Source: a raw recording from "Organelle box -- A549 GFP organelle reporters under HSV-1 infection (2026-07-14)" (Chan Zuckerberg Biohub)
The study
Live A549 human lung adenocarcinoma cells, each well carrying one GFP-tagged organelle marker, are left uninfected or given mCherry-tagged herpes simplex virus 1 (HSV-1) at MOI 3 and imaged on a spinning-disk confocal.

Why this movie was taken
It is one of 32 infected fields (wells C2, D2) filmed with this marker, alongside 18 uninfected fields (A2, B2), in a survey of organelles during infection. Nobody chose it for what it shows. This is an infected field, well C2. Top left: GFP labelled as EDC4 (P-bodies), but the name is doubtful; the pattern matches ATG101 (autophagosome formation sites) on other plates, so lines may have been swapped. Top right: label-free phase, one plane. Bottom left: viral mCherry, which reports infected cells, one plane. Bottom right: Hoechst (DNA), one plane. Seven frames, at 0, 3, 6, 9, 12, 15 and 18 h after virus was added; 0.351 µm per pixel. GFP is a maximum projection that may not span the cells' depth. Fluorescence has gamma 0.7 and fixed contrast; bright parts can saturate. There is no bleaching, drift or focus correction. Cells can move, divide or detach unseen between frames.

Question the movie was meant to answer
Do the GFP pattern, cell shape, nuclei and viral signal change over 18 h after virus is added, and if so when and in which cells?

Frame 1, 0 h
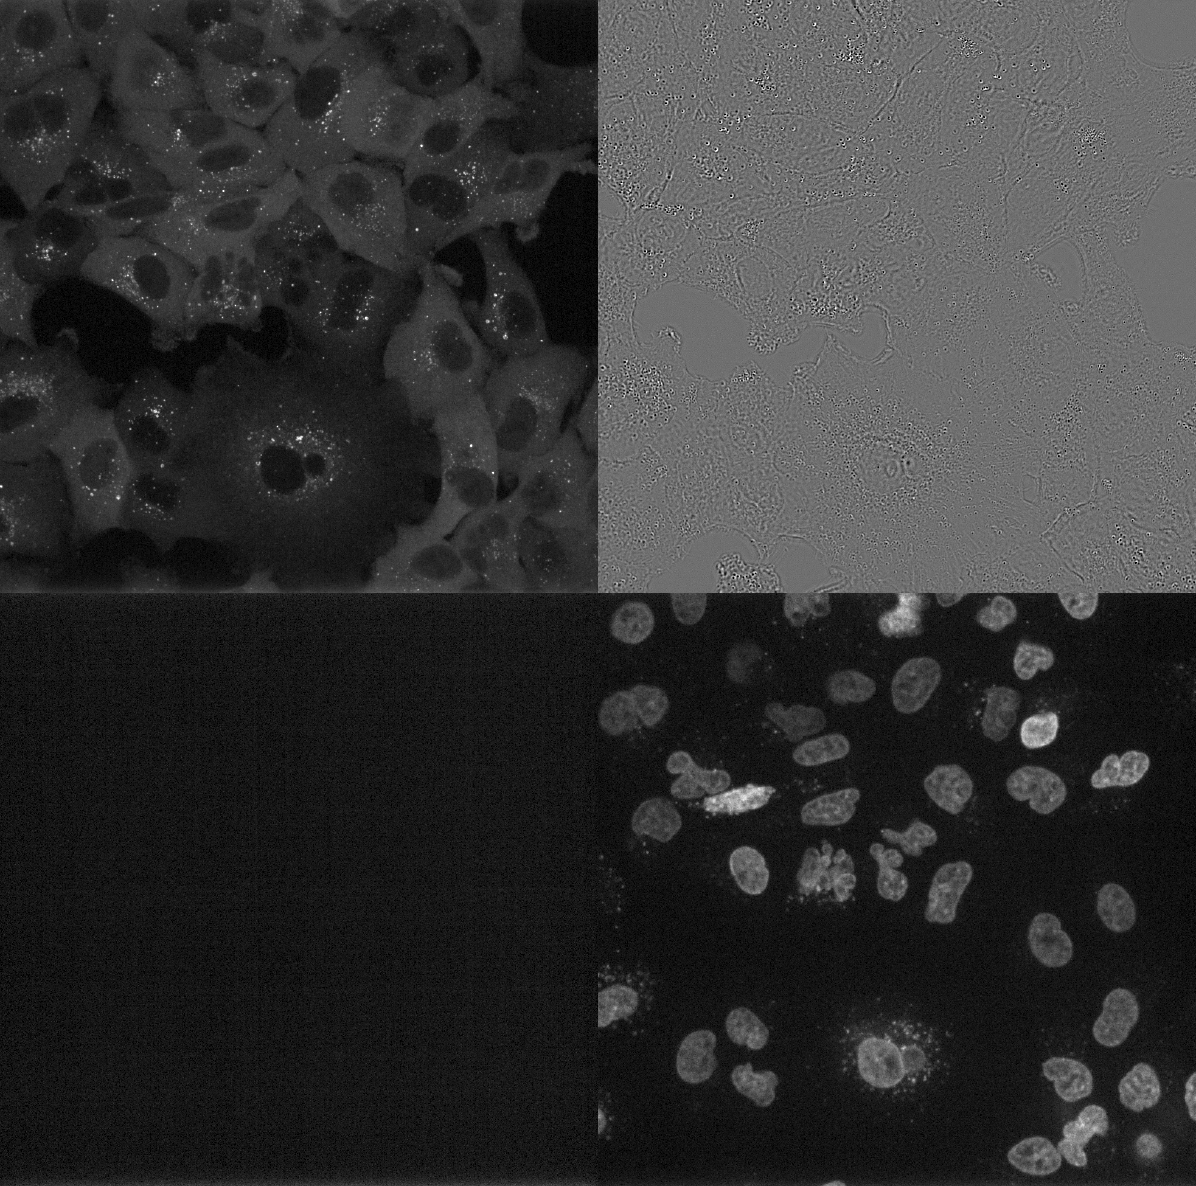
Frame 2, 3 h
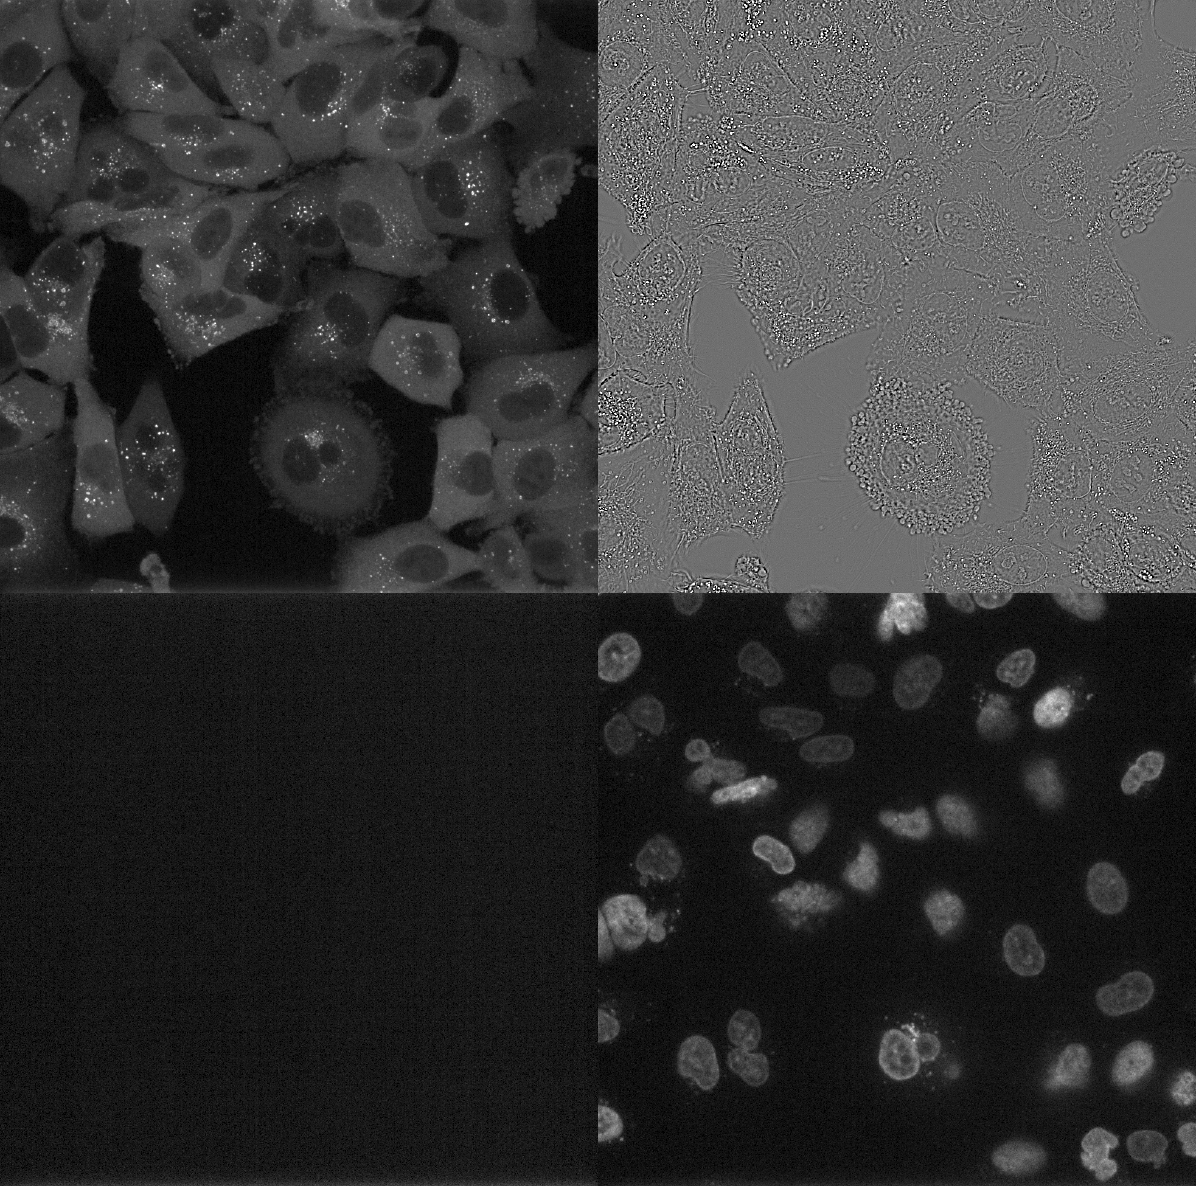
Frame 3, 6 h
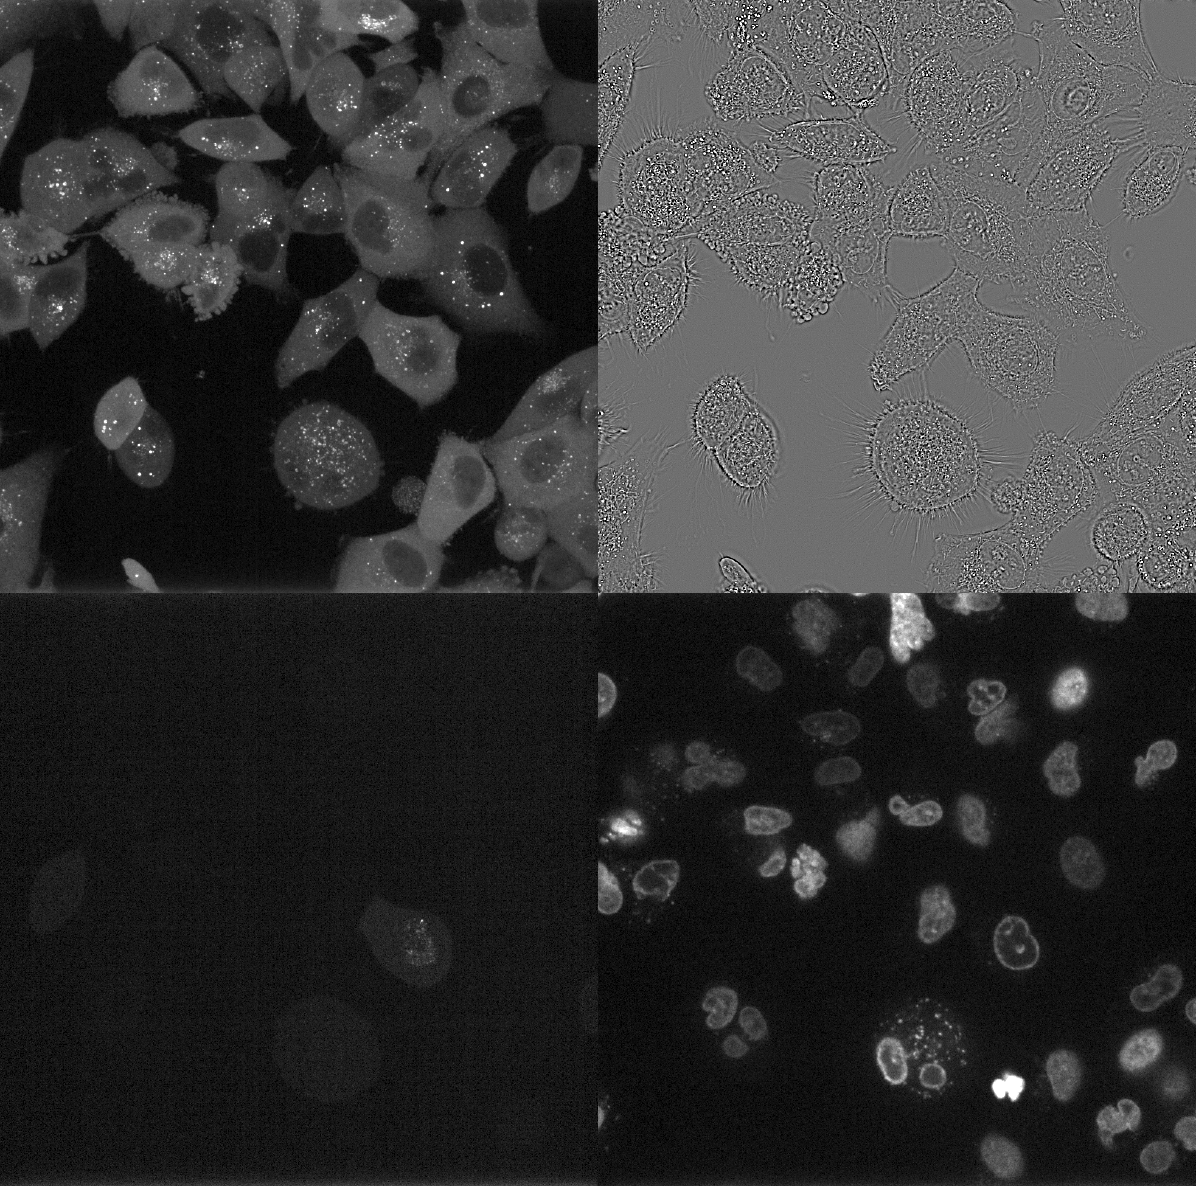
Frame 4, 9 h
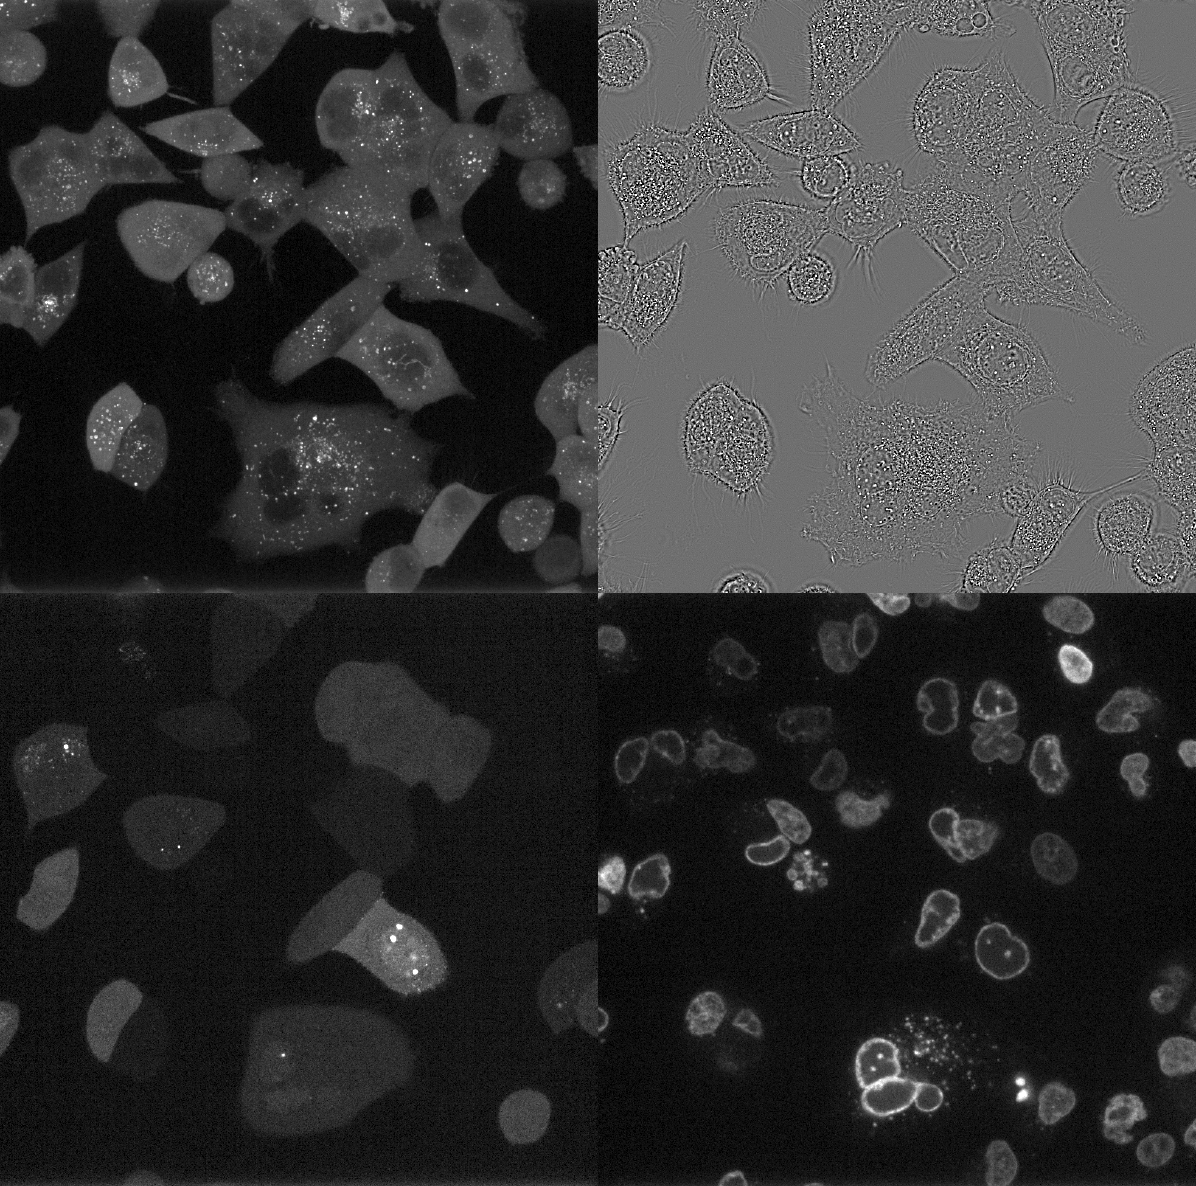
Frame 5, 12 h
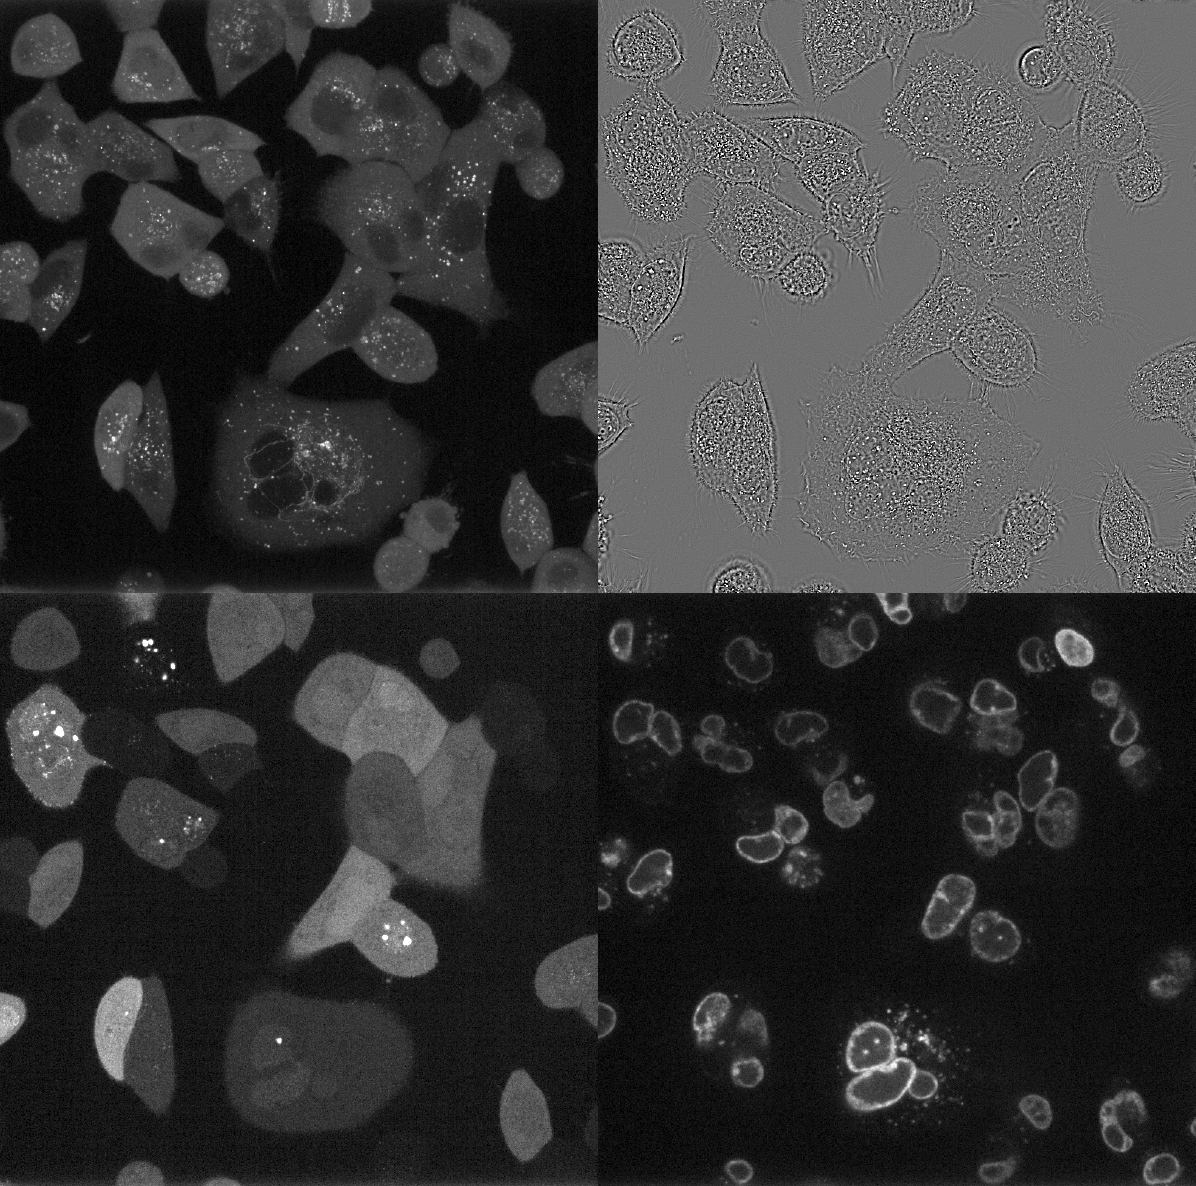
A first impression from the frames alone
The sheet contracts before most cells show viral mCherry, and the giant cell then partly re-spreads while its viral signal rises. Seen: the giant cell retracts into a blebbed disc by 3 h, covered area falls from about 80% to 60% between 3 and 6 h, and the giant cell is spread again at 9 h with more mCherry. The earlier notes report that uninfected fields spread over the same time and that two other infected fields shrank. Inference: a fast response to entry, immediate early proteins, or a soluble component of the inoculum raises contractility or lowers adhesion, and it can reverse. It is therefore distinct from late cytopathic rounding.

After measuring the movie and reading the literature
Infected-well cells shrink before most show viral signal
In four herpes-infected fields, but not in two uninfected ones, lung cells pull in their edges by the 6-hour frame, before most show the virus's red reporter; one giant cell covers more ground again afterwards.

The deciding test is missing. No field received mock or inactivated inoculum as far as the record says, so cause is inferred.

What is seen is a sheet pulling apart before most cells show viral mCherry. In the main movie, covered area falls from 83% to 62% between 3 and 6 h while nuclei go from 45 to 44, so cells shrink rather than leave. Other thresholds agree. At 6 h 9% of cell area is mCherry-positive; at 18 h, 96%. All four infected fields opened, in two wells, lose 23-27% of area per nucleus between frames 2 and 3; neither of two uninfected fields does. Among linked cells with no mCherry through 6 h, 21 of 31 lost over 20% of their area, against 3 of 17 uninfected cells. Those areas are approximate, and cells of one field are not independent.

Does shrinkage follow infection cell by cell? Not clearly. Cells red by 6 h were smaller at 3 h (0.73 of start, n=4) than cells first red at 9 h (0.97, n=19). By 6 h this order is gone, and two of three never-red cells shrank as well. One field, D2_15, had already shrunk by its second frame. An early viral effect remains my first choice (55%), with a soluble or handling effect (20%) and recoil from lost neighbours (15%) open. Contractility, adhesion and immediate-early proteins were not measured.

The giant cell shrinks from 5,640 to 1,980 µm2 by 3 h, blebbing, with no detectable mCherry, and to 1,260 µm2 at 6 h, when mCherry is already visible. It then covers 3,490 µm2 at 9 h and stays near that, about two thirds of its start. A second large nucleus comes into view at 9 h, so fusion is not excluded. This is one measured cell; similar re-extension in D2_15 was seen by eye and not counted. The sheet does not recover, so a process separate from classical rounding is not shown.

Could the imaging produce this? A projection that misses thin lamellae could exaggerate retraction, but phase outlines and the mCherry footprint agree for the giant cell. Single-plane, clipped mCherry can miss weak expression, so 'before mCherry' means before it is detectable, with 3 h resolution.

HSV-1 rounding is classical. The nearest paper opened, PMC6249643, saw HSV-1 effects from 8-10 h and shrink-and-recover cycles only for vaccinia. What is left as new is the timing in A549 cells and one cell's partial recovery: a new case of a known kind.

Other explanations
1. Soluble component, or medium/handling given with the inoculum (about 20%). For: 2 of 3 never-red and 2 of 4 late-red cells also shrink; D2_15 shrinks by the second frame. Against: mostly delayed to 3-6 h and lasting to the end. Not excluded; record gives no control inoculum.
2. Recoil when neighbours detach (about 15%). For: gaps precede some retractions. Against: edge cells also retract, while gap-edge cells in controls spread. No cell-resolved test was made.
3. Other well difference (about 4%): two infected, two uninfected wells only.
4. Cell loss (about 3%). Against: main nuclei 45 to 44; C2_6 41 to 38, too few to explain the fall.
5. Imaging (about 3%): a maximum projection missing the basal lamella, dim GFP, or focus change could mimic retraction. Against: four thresholds, phase outlines, and single-plane mCherry footprint of the giant cell (1,125 at 6 h, 2,606 µm2 at 9 h) agree. The reporter side is weaker: one plane, clipped black point, so 'negative' means undetected.
For the giant cell alone: re-spreading about 70%; fusion or engulfment adding area and a nucleus about 30%.

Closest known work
Nearest, PMC6249643 (opened, passages): label-free imaging of vaccinia, HSV-1 and rhinovirus in HeLa. Same: HSV-1 cytopathic change in live cells (seen from 8-10 h, MOI 10); vaccinia gives shrink-and-recover phases. Differs: volume, not spread area; the abstract states oscillations for vaccinia but not HSV; the HSV series read was sampled at 0, 8, 10 h and on. Left as new: retraction by 6 h in A549 ahead of the reporter, and one cell's recovery.
PMC8500954 (opened, passages): HSV-1 raises active RhoA at 12 h in trabecular meshwork cells, with stress fibres reduced by a ROCK inhibitor. Later, another cell type.
PMC5215335 (opened, passages): cells infected with virus lacking pUL7/pUL51 are smaller and rounder at 8 h than wild-type-infected or uninfected fibroblasts. Bears on adhesion; no recovery described there.
PMC10317221 (opened, passages): rounding and lost contacts are classical HSV-1 effects, absent with late translational shutoff.
PMC5676043 (opened, passages): single-cell HSV-1 time-lapse; no early contraction in the passages read.
PMC5425256 (abstract only): vaccinia F11 contraction via ROCK from 2 h.

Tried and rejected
Connected-component segmentation of the giant cell merged it with neighbours except at 6 h; hand ROIs replaced it (a check crashed on a size mismatch). Cell loss as the main cause: rejected by nuclear counts. Sheet-wide recovery: not found. Ordering of shrinkage by mCherry onset: a hint at 3 h (n=4 early cells), gone at 6 h, so not used as proof. Earlier wording that GFP brightness rises in retracting cells was dropped, as it was not measured per cell across fields. B2_2, B2_4, A2_3 and A2_7 not opened (limit of five).

